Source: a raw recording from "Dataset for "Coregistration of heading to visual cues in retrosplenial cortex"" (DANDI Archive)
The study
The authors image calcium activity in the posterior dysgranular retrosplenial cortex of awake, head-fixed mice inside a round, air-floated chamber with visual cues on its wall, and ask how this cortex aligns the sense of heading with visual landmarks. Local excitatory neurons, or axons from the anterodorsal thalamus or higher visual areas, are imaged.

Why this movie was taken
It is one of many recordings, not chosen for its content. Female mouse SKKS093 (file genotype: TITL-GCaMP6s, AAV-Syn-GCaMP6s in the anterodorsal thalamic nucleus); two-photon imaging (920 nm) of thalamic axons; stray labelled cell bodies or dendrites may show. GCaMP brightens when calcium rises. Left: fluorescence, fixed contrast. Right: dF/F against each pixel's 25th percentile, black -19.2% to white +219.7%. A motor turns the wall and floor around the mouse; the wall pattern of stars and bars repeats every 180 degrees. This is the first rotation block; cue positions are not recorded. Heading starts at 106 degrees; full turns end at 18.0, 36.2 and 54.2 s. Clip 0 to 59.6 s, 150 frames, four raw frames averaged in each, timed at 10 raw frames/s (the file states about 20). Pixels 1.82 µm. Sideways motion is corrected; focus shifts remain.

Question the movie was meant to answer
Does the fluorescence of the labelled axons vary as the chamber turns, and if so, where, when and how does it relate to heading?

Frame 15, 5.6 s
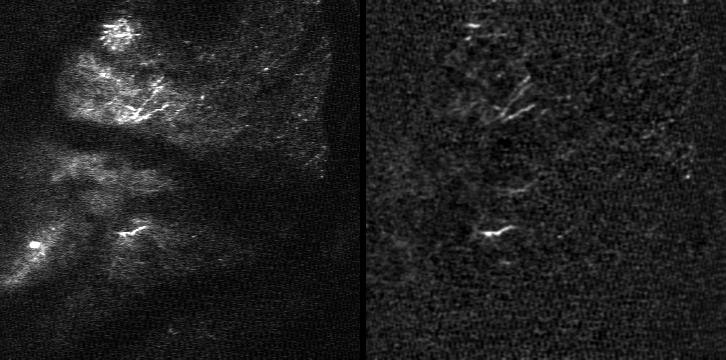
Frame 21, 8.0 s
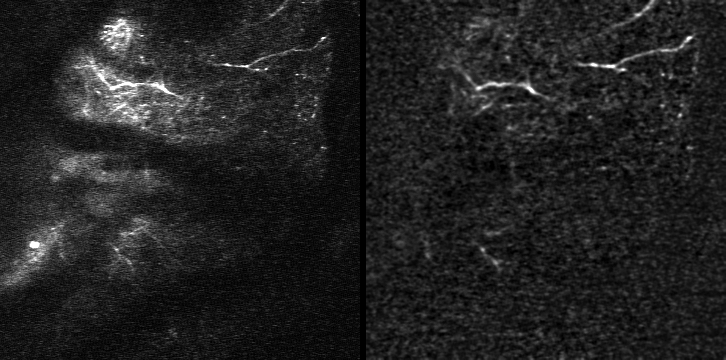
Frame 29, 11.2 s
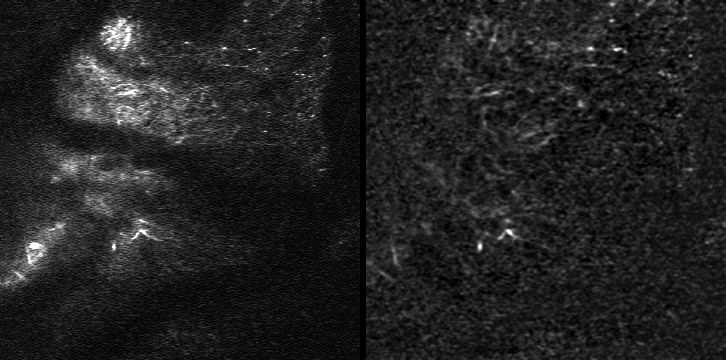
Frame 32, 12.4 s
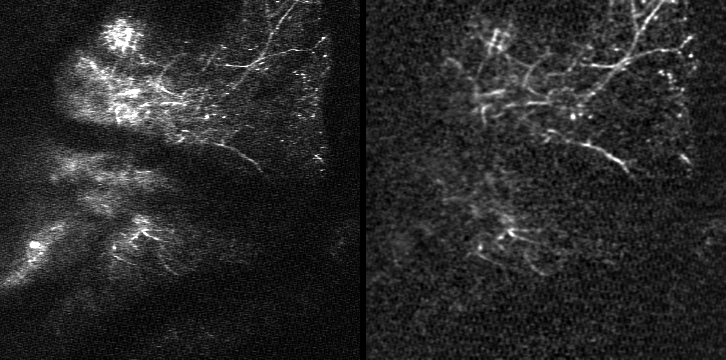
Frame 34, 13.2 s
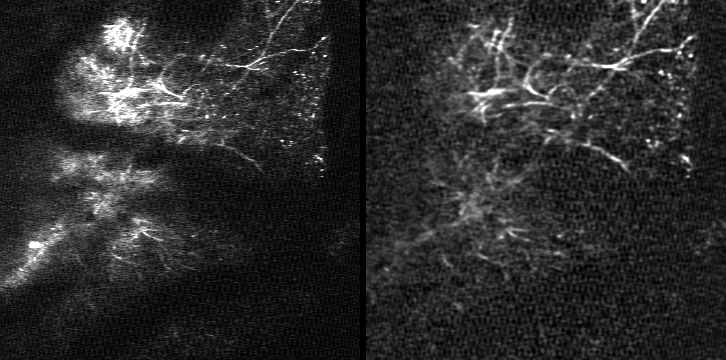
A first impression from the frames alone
Processes that fire together in one turn do not fire together later, which a simple drift of internal heading would not predict. At 4.8 to 5.6 s the patch fork, cluster process and separate axon are all raised. Near 40.8 s the same-looking fork flares without the other two, accompanied by a curved process that was silent before. The cluster process fires near 20, 33 and 35 s without the fork. Likewise, the patch and far-side processes rise together near 8 s, but only the far-side one clearly returns at 12.4 to 13.2 s. Established knowledge: head-direction cells tend to keep their relative preferences when the represented heading drifts. Inference: a drifting but intact heading signal cannot alone explain these pairings, leaving non-directional inputs, loss of coherence, unreliable firing, axon misidentification or focus. Very few pairs and repeats are available.

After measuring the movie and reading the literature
Labelled brain processes change firing partners between events
In a mouse whose surroundings turned slowly, one labelled fibre in retrosplenial cortex lit up three times over two one-minute clips, each time with a different set of the three companions followed, but these clips cannot tell whether the compass signal itself broke up or the fibres are simply unreliable, mixed or partly out of focus.

Tests that could decide the claim could not be run: no dark or stationary block, no depth reference and no proof of cell identity. The verdict is therefore limited.

A compass made of cells with fixed relative preferences predicts that, if internal heading slips, all cells slip together. The first reader saw processes that seem to break this rule. What is seen is real. A three-armed fork fires at 4.8 s (heading 204) and 40.4 s (heading 191) with matching shape. A cluster process and a lower axon accompany the first event; a curved process accompanies the second. In another recording of the same field, the fork fires without any of the three. So over three fork events, none of the three pairings repeats. Two details were overstated: the curved process had small earlier rises, and one limb of the patch process seen at 8 s returns at 12-14 s.

Focus is an unlikely cause for the cluster process, whose surrounding texture is stable (0.93, ceiling 0.97). It remains possible for the lower and right-hand processes (0.64-0.67, ceiling about 0.86). The clip is a single plane and 600 of 7550 raw frames, so few repeats exist; averaging cannot make events of this length.

Across the field, pair correlations in one half-minute do not predict the other (r=-0.17, 10 ROIs) or the second recording (r=-0.03, 15 ROIs). Companions at a recurrence overlap as chance predicts (28 against 28.3). Other measurements point the opposite way. Before duplicate processes are removed, r is 0.15 (p=0.084), and population similarity at recurrences is slightly above its null in 62% of 21 cases. Only one of five other movies shows securely preserved pair structure (r=0.33), so this field is not shown to be unusual. Simulated rings with unreliable cells still gave r near 0.6, so unreliability of compass cells alone does not suffice, though the simulation ignores overlapping fluorescence.

The account I favour, which is inferred, is a mixed set of labelled processes, many untuned, each responding on few passes. Drift is not needed for the fork's two events, which share a heading, but in the second recording the fork fires near heading 2, so it is not shown to be heading-locked. The paper selects reliable ROIs and averages them, and the file's genotype and virus differ from its Methods.

The nearest work opened, PMC9770022, shows head-direction cells losing directionality in rotation with pair coherence kept, marginally not in darkness. What is left as new is three changed pairings in one field of one mouse, not evidence that the compass came apart.

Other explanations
1. Coherent but drifting heading, with missing companions lost to focus: about 0.2. For: lower-fan and right-side texture 0.64-0.67 against a ceiling of about 0.86; population similarity slightly above null. Against: the cluster process is in stable texture, fires at 33-35 s without the fork and is absent when the fork fires at 40 s; in rec_16005691 fork, lower axon and curved process are all visible but at different times.
2. True loss of coherence or change of gain in the ADN compass: about 0.07. For: no conserved pair structure found in this field. Against or missing: 10-18 usable ROIs, identity unproven, no dark block, and only 1 of 5 other movies gives a secure positive control.
3. Two different processes sharing the fork pixels: about 0.05. Against: all arms match in three events.
4. Wholly non-axonal structures (dendrites, glia): about 0.08. Widths of 5-6.4 µm are the same as puncta (median 5.9 µm), so width cannot decide.

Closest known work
Nearest: PMC9770022 (passages read). Rat ADN head-direction cells under passive or head-fixed rotation. Same: cells keep firing while directionality falls; co-recorded pairs (six in Experiment 2) stay coherent, marginally not in dark rotation, which the authors attribute to drift. Differs: electrophysiology and fast rotation of the animal; here the surround turns slowly around a still head.
PMC10932540 (passages read): ADN pair offsets rigid (r=0.92), RSC less so (0.73); freely moving.
PMC10060160 (passages read): thalamic calcium imaging; network gain varies during cue conflict and drift, which could drop responses but would not by itself exchange companions.
PMC10082791 (passages read): source paper.
Left as new: only a description, in one field of one mouse, of three changed pairings among labelled processes.

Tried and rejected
- Population-vector recurrence by heading lag: no 360-degree return in the main movie; best shifts for turns 1-2, 2-3, 1-3 are 108, 66 and -18 deg, all at near-zero or negative similarity.
- Raw split-half pair correlations of 0.52-0.66 in four other movies looked like a contrast with this field. With same-process ROIs removed they are 0.18-0.60 and mostly not significant. Contrast dropped.
- Headings matching modulo 180 across recordings (fork 204/191 vs about 2; lower axon 220 vs about 35; curved 183 vs about 161): three processes picked by eye, and no 180 locking in the population (-0.01).
- Width as axon/dendrite test: resolution-limited.
- Two ROI runs gave no result.
- Raw-data processing: four-frame averaging (0.4 s) could blur order but not create or remove events lasting 2-4 s; rigid correction leaves shifts up to 0.9 px. The single plane can hide a companion by focus, and the 60 s excerpt (600 of 7550 raw frames) gives so few repeats that chance re-pairing cannot be excluded.

